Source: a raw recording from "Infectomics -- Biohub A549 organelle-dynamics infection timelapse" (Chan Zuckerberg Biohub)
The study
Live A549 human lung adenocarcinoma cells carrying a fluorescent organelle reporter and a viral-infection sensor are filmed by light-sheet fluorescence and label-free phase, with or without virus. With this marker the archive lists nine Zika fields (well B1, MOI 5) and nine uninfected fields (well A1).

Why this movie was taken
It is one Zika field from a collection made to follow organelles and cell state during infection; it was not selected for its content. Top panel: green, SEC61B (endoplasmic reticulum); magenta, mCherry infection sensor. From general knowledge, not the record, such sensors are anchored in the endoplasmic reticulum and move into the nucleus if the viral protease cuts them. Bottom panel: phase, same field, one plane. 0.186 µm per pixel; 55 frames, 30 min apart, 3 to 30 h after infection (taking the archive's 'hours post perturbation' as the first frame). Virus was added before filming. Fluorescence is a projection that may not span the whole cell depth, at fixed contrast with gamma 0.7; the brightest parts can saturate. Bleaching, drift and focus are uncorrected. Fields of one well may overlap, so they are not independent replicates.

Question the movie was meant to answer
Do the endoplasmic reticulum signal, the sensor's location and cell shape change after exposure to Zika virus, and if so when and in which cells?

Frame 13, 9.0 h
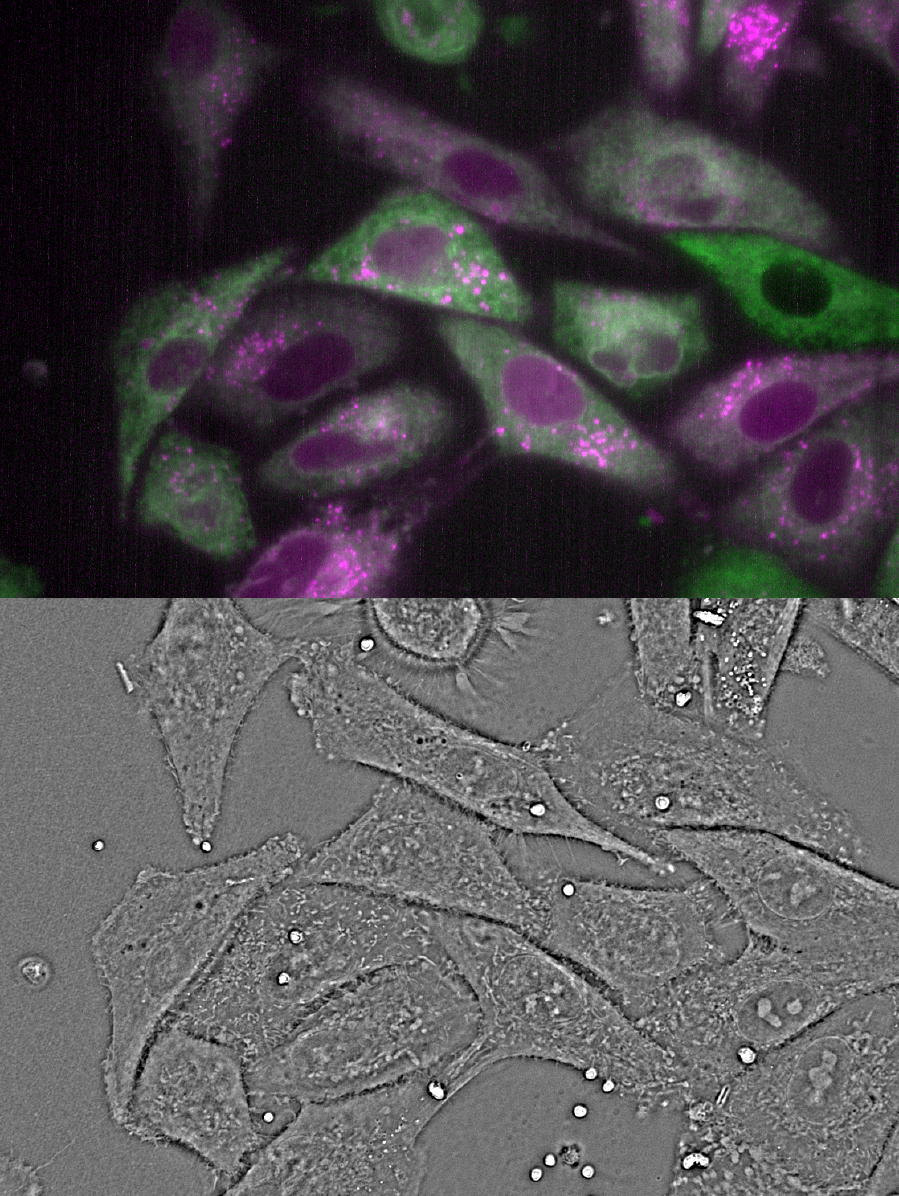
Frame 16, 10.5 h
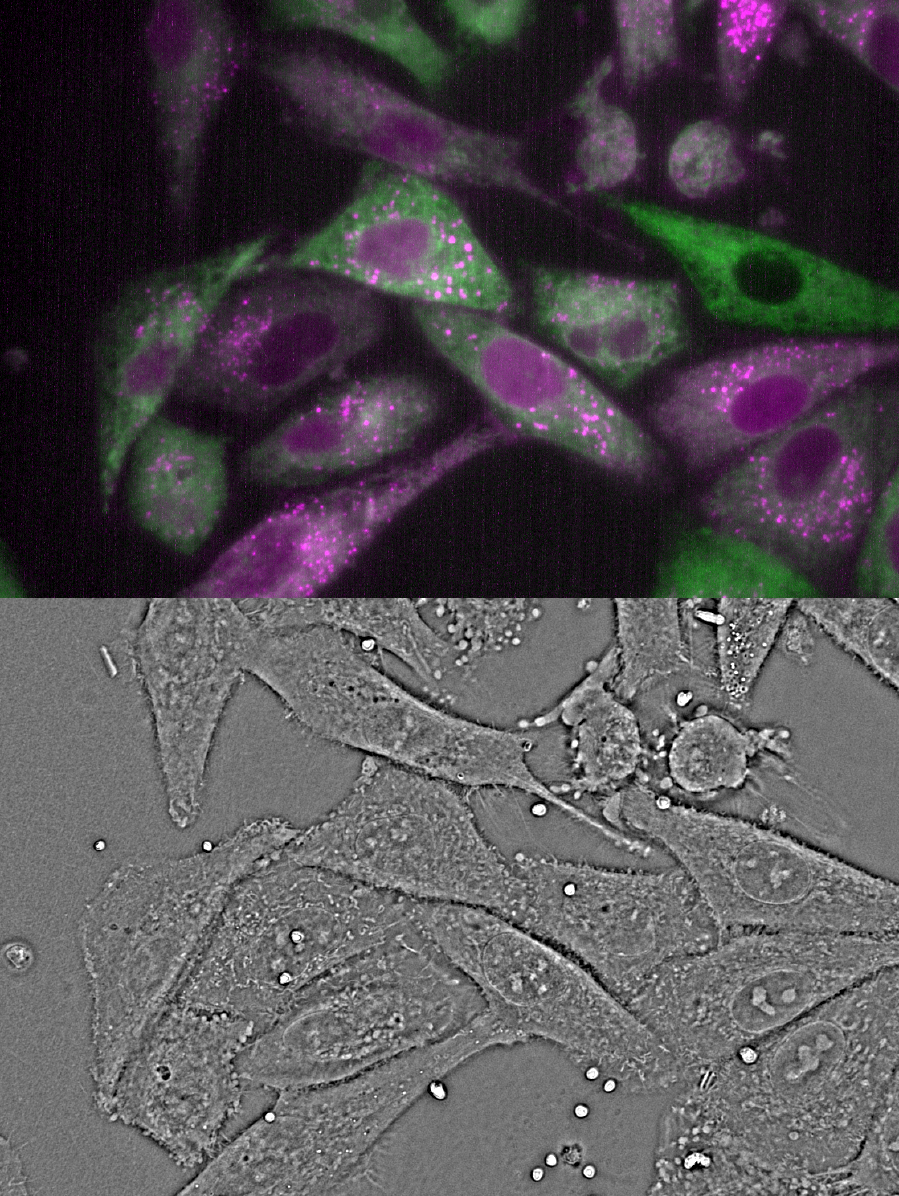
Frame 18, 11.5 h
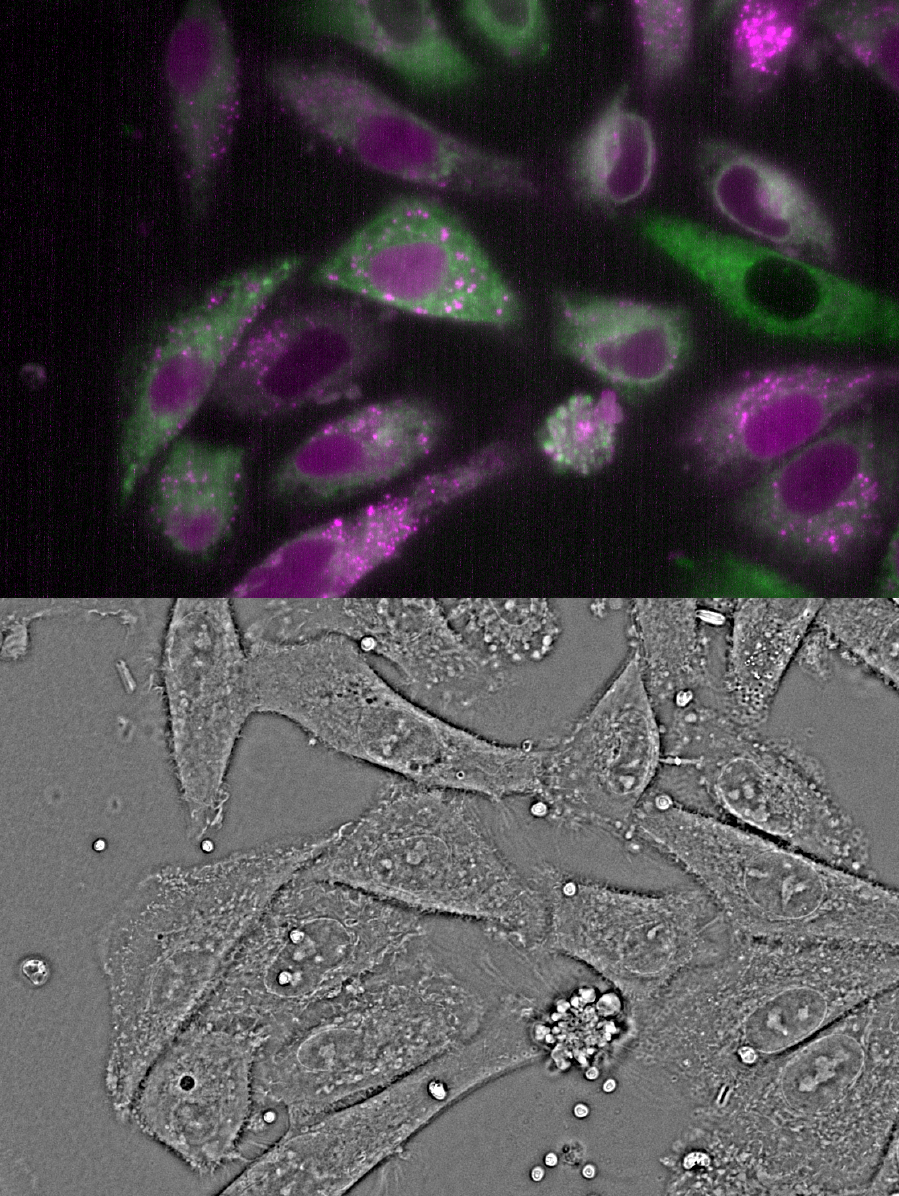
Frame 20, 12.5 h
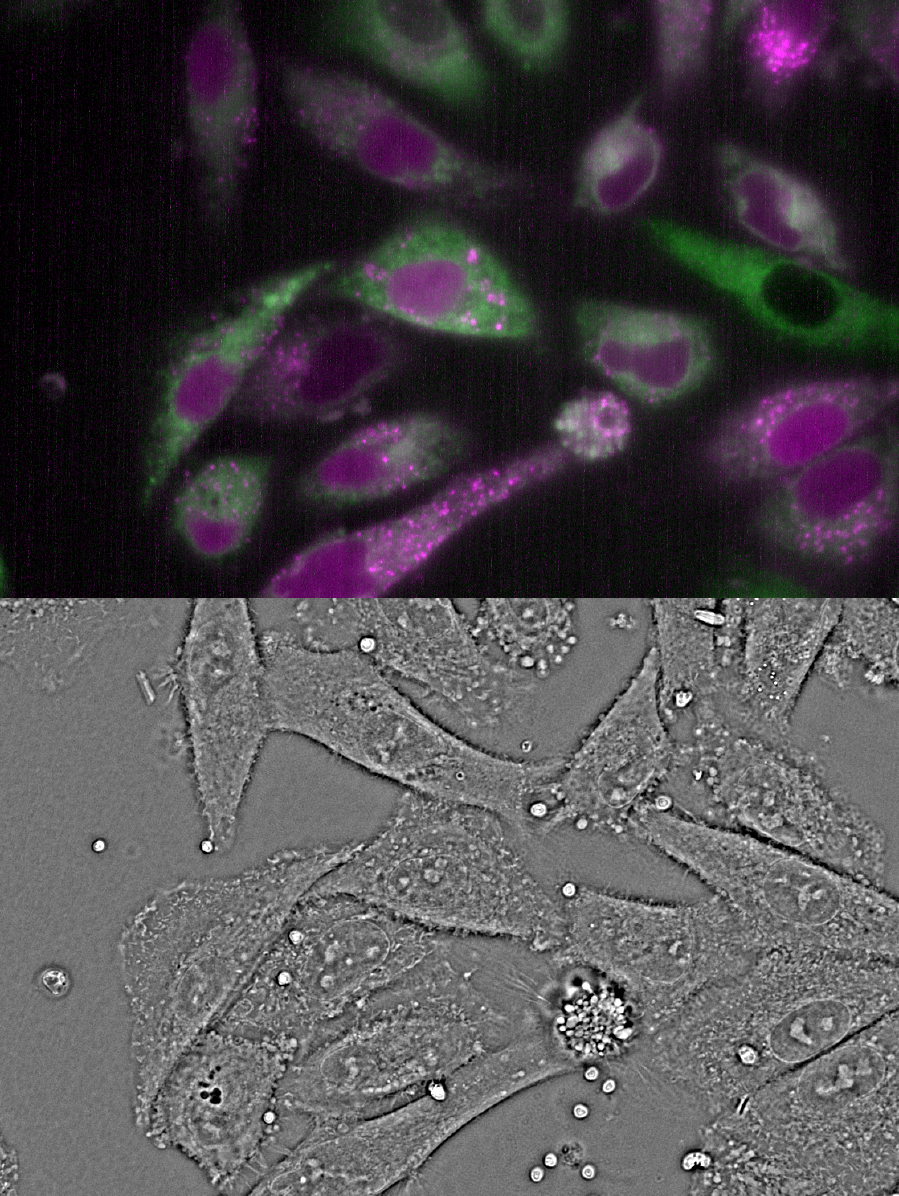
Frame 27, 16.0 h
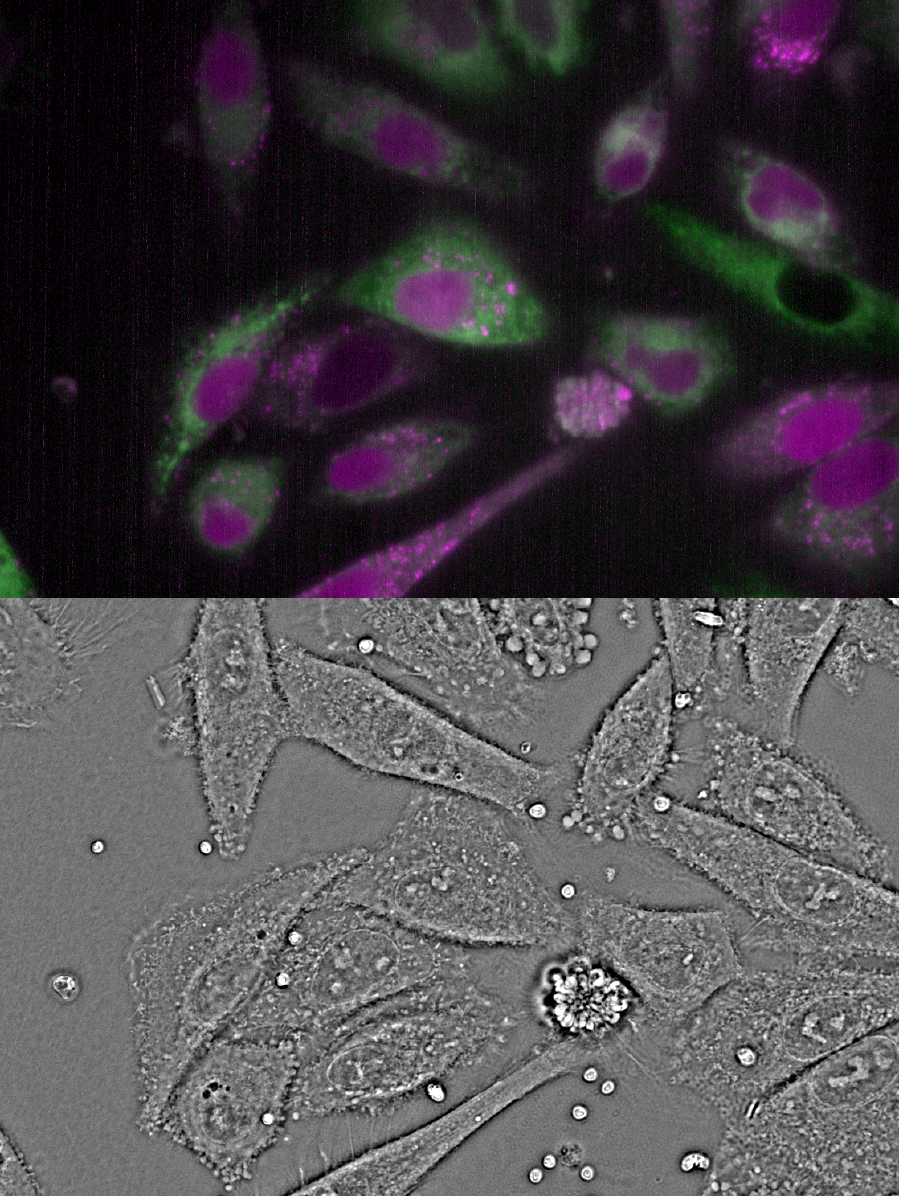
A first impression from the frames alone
The strongest sensor release occurs in spread cells that survive and remodel their ER least. Seen and measured in the notes: the triangular and left nuclei reach about five to eight times their cytoplasmic mCherry yet stay spread at 30 h, while cells with less extreme shifts die or build ER masses. Inference: cumulative protease output, ER remodelling and death may be separable outcomes, perhaps through differing virus replication, survival signalling or sensor turnover. The ratio also depends on sensor expression and on how fast cytoplasmic sensor is lost, so it is not a direct measure of viral load.

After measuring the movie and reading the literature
Brightest nuclear sensor: no clear fate link
Two Zika-exposed cells do end the film with the brightest nuclear sensor while still attached, but across five fields of one well 4 of the 10 brightest cells at 30 h had a massed or vacuolated endoplasmic reticulum, as did 15 of all 40, and a possible link between sensor shift and survival remains weak.

The claim is that the two cells releasing most sensor, the triangular cell and its left neighbour, are those that survive and remodel their endoplasmic reticulum (ER) least. The decisive test, viral load in the tracked cells, cannot be run: nothing viral was stained.

Seen: of 9 tracked cells present at 30 h, these two have the brightest nuclei, 0.45 and 0.51 against 0.25 or less. They are attached and unsaturated, and the shift is absent from the uninfected field opened.

Not seen: by ratio, 3 of 9 cells exceed both, and the ratio changes threefold or more with ring placement. In 16 of 16 frames to 11 h the brightest nucleus belongs to the central cell, the first to die. The left cell develops bright peripheral ER foci, vacuoles and retraction; the triangular nucleus shrinks from 112 to 66 µm² in the last 4.5 h. Survival is cut off at 30 h.

Across five Zika fields of one well I placed 52 cells by hand and scored fate by eye, unblinded. ER-mass cells are 4 of the 10 brightest at 30 h and 15 of 40 overall, and brightness separates ER-mass from spread cells at no time.

Survival is less clear-cut. Absolute brightness did not significantly predict death within fields, but cells that later died had lower nuclear/cytoplasmic ratios (AUC 0.25): 1 of the 13 highest died against 10 of 39 others. Correcting for cytoplasmic sensor did not remove this (AUC 0.20-0.27). It is borderline within fields, is mostly not significant without the main movie, and draws on little-shifted cells. It favours the first reader and stays open.

My explanation, that end-point brightness mixes sensor expression with lifetime, is inference. Late brightness follows cytoplasmic sensor at 12.5 h in 5 of 5 fields, but sensor before the shift did not significantly predict it in the main movie, and the left cell rose from a dim start. Projection and blur can alter ratios and ranks but not create the shift; ranking only survivors produced part of the finding.

The record reports nothing on this. The nearest paper opened, PMC5850402, shows in A549 cells that most shifted cells die. PMC9640912 shows reporter and ER signal rising together in dengue infection, opposite to the claim. What would decide it: an expression-corrected sensor, longer filming, separate wells, and NS3 or RNA staining of the tracked cells.

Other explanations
1. A stronger shift really marks longer survival (first reader's survival half). About 25%. For: lower N/C in cells that later died, AUC 0.25 (p 0.014 at 12.5 h, 0.011 at 16 h; 11 dead, 41 alive), 0.27 and 0.17 (p 0.045, 0.007) at 19.5 and 23 h; nuclear mCherry itself 0.24, p 0.041 at 23 h. 1 of 13 highest-N/C cells died against 10 of 39 at both 12.5 and 16 h. Against: within fields p 0.04, 0.08, 0.05 at 12.5, 16, 19.5 h; without the main movie 0.26, 0.14, 0.20. Expression-corrected, within-field p 0.04, 0.10, 0.13, 0.07 at 12.5-23 h; without the main movie 0.25, 0.15, 0.26, 0.045; among cells shifted by 12.5 h 0.04, 0.36, 0.96, 0.46. Much comes from little-shifted cells: 4 of 11 with N/C below 0.9 at 12.5 h died, 7 of 41 above it. Many times tested, no correction; fate scored by eye, not blind; deaths before 12.5 h, including the strong cell C, left out.

2. Protease output, ER remodelling and death are separable. About 10%. The absent brightness-ER link fits, but a readout mixed with expression would give the same.

3. Ring placement, blur and nuclear shrinkage. They set the size of the ratios but not the shift, which the uninfected field lacks.

4. T and L infected later. Under 10%: N/C stays at or above 1 from 10.0 h in T and 10.5 h in L; other cells 7.5-17 h, N and G never.

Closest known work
Nearest: PMC5850402 (opened), A549 cells with a Zika protease NLS-GFP sensor, live. Same: nuclear shift linked to death per cell in the same line; more than half die within 16 h of the shift, about 80% by 40 h, a very small share survive; nuclear signal can weaken through decreased expression or stability; unshifted cells rarely die. Differs: no ER marker; in the passages read I saw no test of shift strength against fate. Left as new: only the weak lead that less-shifted cells died sooner, which runs against its unshifted cells rarely dying.

PMC9640912 (opened): sensor plus ER marker, dengue in U2OS. Reporter rises from about 8 h, mock flat; reporter and perinuclear ER signal correlate strongly and positively, opposite to the claim.

PMC5225315 (opened): dengue and Zika repress host translation (dengue also in A549); makes unequal sensor synthesis plausible; no sensor imaging in the passages read.

PMC12197577 (opened): review; describes a protease reporter imaged with chromatin condensation and cell death at single-cell resolution.

PMC5826272 (not opened, abstract only): extreme heterogeneity of dengue and Zika abundance between cells.

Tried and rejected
Saturation. First-reader ratios: reached only with some ring choices. ER asymmetry index: rank correlation with nuclear mCherry 0.15 at 23 h and -0.14 at 30 h, not significant; it separated hand-scored mass from spread cells only at 26.5 h (AUC 0.73), so it is weak, and the ER-link test rests on hand classes scored with the sensor visible. The 'spread' class is every surviving cell not scored as mass and includes some rounded or vacuolated cells. SEC61 retention as predictor of nuclear gain: rho 0.09-0.28, p 0.06-0.53. Early expression as predictor in the main movie: not significant. Field overlap by phase correlation failed because fixed bright specks dominate at zero shift. Cell other4 d divides at about 23.5-25.5 h and its sensor disperses beforehand; excluded. My first draft said T's N/C crosses 1 at about 9 h; it is 10.0 h.

Projection and excerpting: a projection that may miss part of the depth adds cytoplasm above and below the nucleus and blurs its edge, and shrinking or rounding cells gain brightness per pixel. This can change ratios and ranks but not make a shift that is absent in the uninfected field. Ranking only cells present at 30 h is itself a selection and produced part of the finding.

